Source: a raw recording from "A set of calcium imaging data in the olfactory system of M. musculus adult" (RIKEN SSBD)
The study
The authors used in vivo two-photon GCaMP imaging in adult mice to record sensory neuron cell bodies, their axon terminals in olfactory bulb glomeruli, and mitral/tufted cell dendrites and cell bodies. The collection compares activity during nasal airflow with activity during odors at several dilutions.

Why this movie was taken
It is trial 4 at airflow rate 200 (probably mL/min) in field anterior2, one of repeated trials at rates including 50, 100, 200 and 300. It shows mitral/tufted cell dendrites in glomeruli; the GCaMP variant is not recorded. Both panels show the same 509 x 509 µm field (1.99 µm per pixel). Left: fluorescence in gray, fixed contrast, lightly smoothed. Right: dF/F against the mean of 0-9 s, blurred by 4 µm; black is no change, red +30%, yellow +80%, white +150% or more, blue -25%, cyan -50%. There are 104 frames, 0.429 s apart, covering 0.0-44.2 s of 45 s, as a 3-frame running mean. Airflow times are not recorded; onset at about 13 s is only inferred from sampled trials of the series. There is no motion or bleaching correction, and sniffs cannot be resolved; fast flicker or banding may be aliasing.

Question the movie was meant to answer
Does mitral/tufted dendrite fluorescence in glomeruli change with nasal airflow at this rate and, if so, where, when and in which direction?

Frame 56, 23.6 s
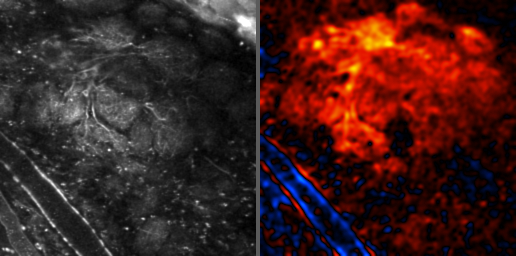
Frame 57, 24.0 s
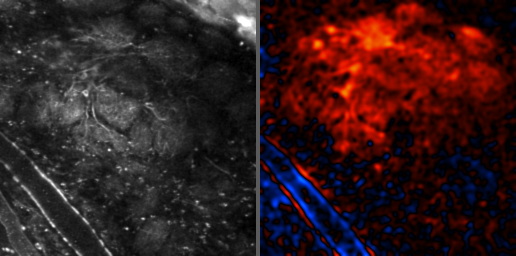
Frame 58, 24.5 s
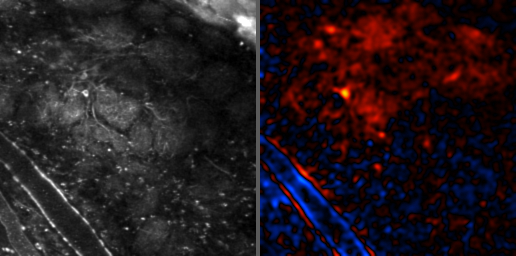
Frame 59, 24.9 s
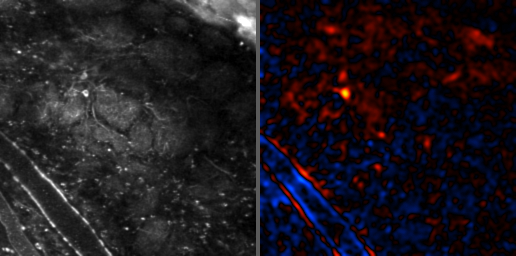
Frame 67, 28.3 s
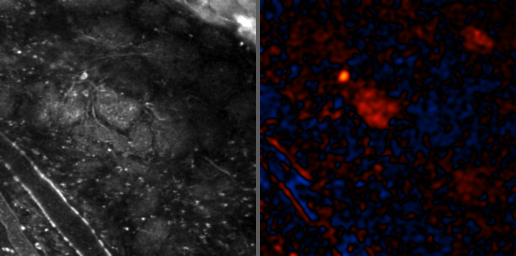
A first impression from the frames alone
Two adjacent neurons fire in a fixed order at presumed flow offset. Seen: the lower cell brightens at 24.0-24.9 s (about +70%) as tufts collapse. The upper one appears at 24.9 s, dominates by 27.5 s and lasts to about 31 s. The notes report the same order in every repeat at this rate and weak versions at lower rates. The upper cell peaks several seconds after the lower one, too long for simple synaptic delay. Inference: release from inhibition with different recovery times, rebound intrinsic firing, or a relay between the cells could time it. Together they could encode the end of sustained flow and the time since it ended.

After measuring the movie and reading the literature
Two neighbouring cells brighten in turn after airflow
In one spot of a mouse's smell centre, two neighbouring cells lit up in the same order, about a second apart, when the activity evoked by air blown through the nose died away, clearly in four of four recordings at the stronger flows and faintly in one at a weaker flow; the cause is untested.

Untested first: no inhibition, breathing, flow trace or cell type was recorded, so cause and meaning stay inferred. All movies show one field, hence one pair of cells in one mouse.

What is seen is a repeatable order. As dendritic tufts fall silent near 24 s, a small cell body among the dendritic shafts brightens to twice its resting value. A second, about 35 µm above it, follows and stays bright until about 31 s. This late order occurs in 5 of 5 movies at rates 100-300. In the four at 200-300, both cells exceed all 327 control discs of the same size; at rate 100 the pair is weak and the lower cell marginal. The half-rise gap is only 0.8-1.7 s; the several-second gap is between peaks. Averaging over three frames blurs both cells alike and limits timing to about 0.4 s, but cannot reverse the order. Sideways movement was under one pixel; depth movement was not measured, and a nearby spot varied by up to +0.32 in one movie.

Rate 50 goes against a simple offset pair. There the lower cell rises at 15.2 s, the same time as an early event that it shows in every movie, and does nothing after 23 s. Only the upper cell, half-rising at 18.0 s after drive fell at 16.9 s, looks tied to the collapse of drive. Across the set, the upper cell follows that collapse by about 1 s in 5 of 6 movies; at rate 100 it waits almost 6 s, perhaps because weak drive persists.

A simple relay fits poorly: in 5 of 5 movies at 100-300 the lower cell's early event is not followed by the upper cell. A relay gated by inhibition remains possible.

The best explanation is release or rebound from inhibition, slower in the upper cell. Two central weaknesses are that suppression of the upper cell during flow appears only after neuropil correction, and that the lower cell also fires during flow. The covarying central and top-right glomeruli suggest wider disinhibition.

The kind of cell is known. Juxtaglomerular OFF cells and inhibited cells that rebound were reported with odors (PMC3578271), and mitral/tufted glomeruli show seconds-long OFF activity (PMC13066794). What is left as new is the fixed order in one neighbouring pair with plain airflow. The source paper could not be read, so it may already show this. That the pair encodes time since flow ended is speculation; flow pulses of several known lengths, with breathing recorded, would test it.

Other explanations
Lower late event is an onset-type (excitatory) response to a change in airflow or to a return of breathing, and only upper is a release response: about 20%. For: lower responds about 2 s after onset in 6 of 6 movies. Against: none decisive; no stimulus or breathing trace.
Relay from lower to upper: about 10%. For: lower leads in every movie. Against: in 5 of 5 movies at 100-300 lower's early event (+0.70 to +1.35 at 16.7 s) is not followed by upper (max +0.02 through 22 s after correction; uncorrected up to +0.33 at 16-22 s). At rate 50 lower's early event is followed by upper, which a relay gated by inhibition would allow.
Breathing, arousal or other state change at offset: about 10%. For: no trace exists. Against: cell-specific, ordered; upper fires at another time at rate 50.
Slower calcium or indicator decay in upper rather than later firing: about 8%. For: upper's plateau is long. Against: its rise is also later, by 0.8-1.7 s.
Motion, focus or vessel change: about 2%. Shifts up to 0.6 px; the two bodies peak at different times. Against this dismissal: depth movement was not measured directly, and the nearby spot varies by up to +0.32 in 300_2.
Encoding of time since flow ended: untested.

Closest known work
Nearest: PMC3578271 (opened), two-photon imaging of mouse juxtaglomerular neurons. Same: OFF cells (3% of responders) that follow odor offset when stimulus duration changes, INHIBITED cells (12%), and rebound spiking above the prestimulus level in 4 of 7. Differs: odor, not plain airflow; passages read describe no fixed order between two neighbouring OFF cells. Left as new: a repeatable order, about 1 s apart at half-rise, in one neighbouring pair, with plain airflow.
PMC13066794 (opened, passages): mitral/tufted glomeruli in awake mice show OFF responses anticorrelated with ON, lasting seconds, with rebound after suppression; release from inhibition is proposed. Differs: glomeruli, odor, no pairwise order.
PMC6397951 (title and opening only): onset latencies of juxtaglomerular cells are narrow within a glomerulus; onset, not offset.
PMC6620393 (title and opening only): superficial tufted-like vasopressin cells mainly inhibited on nerve stimulation; possible cell type only.

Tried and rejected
My earlier claim that rate 50 shows the whole pair timed by the collapse of drive: withdrawn. Its lower event has the onset timing seen in the other movies.
Random bright pixels or neuropil as source of the late events: rejected for 200-300 by 327 control discs and four corrections; marginal at 100.
Three-frame averaging: it blurs both cells equally and cannot reverse their order, but limits each time to about ±0.4 s. Raster row difference is within one frame. Excerpting: whole 44 s was used. Focal-plane projection: a single plane, so depth movement is not excluded directly.
Neuropil-free proof of upper-cell inhibition: not obtained.
Order in spontaneous activity: pre-flow correlations inconsistent, -0.57 to +0.43.
Field-wide step at 23.7 s in 50_4: not clear, unlike 100_1 and 200_4, so whether flow at 50 ended early or its drive adapted cannot be told.
Pixel-wide search for other late cells: dominated by dim borders and noise, not used.

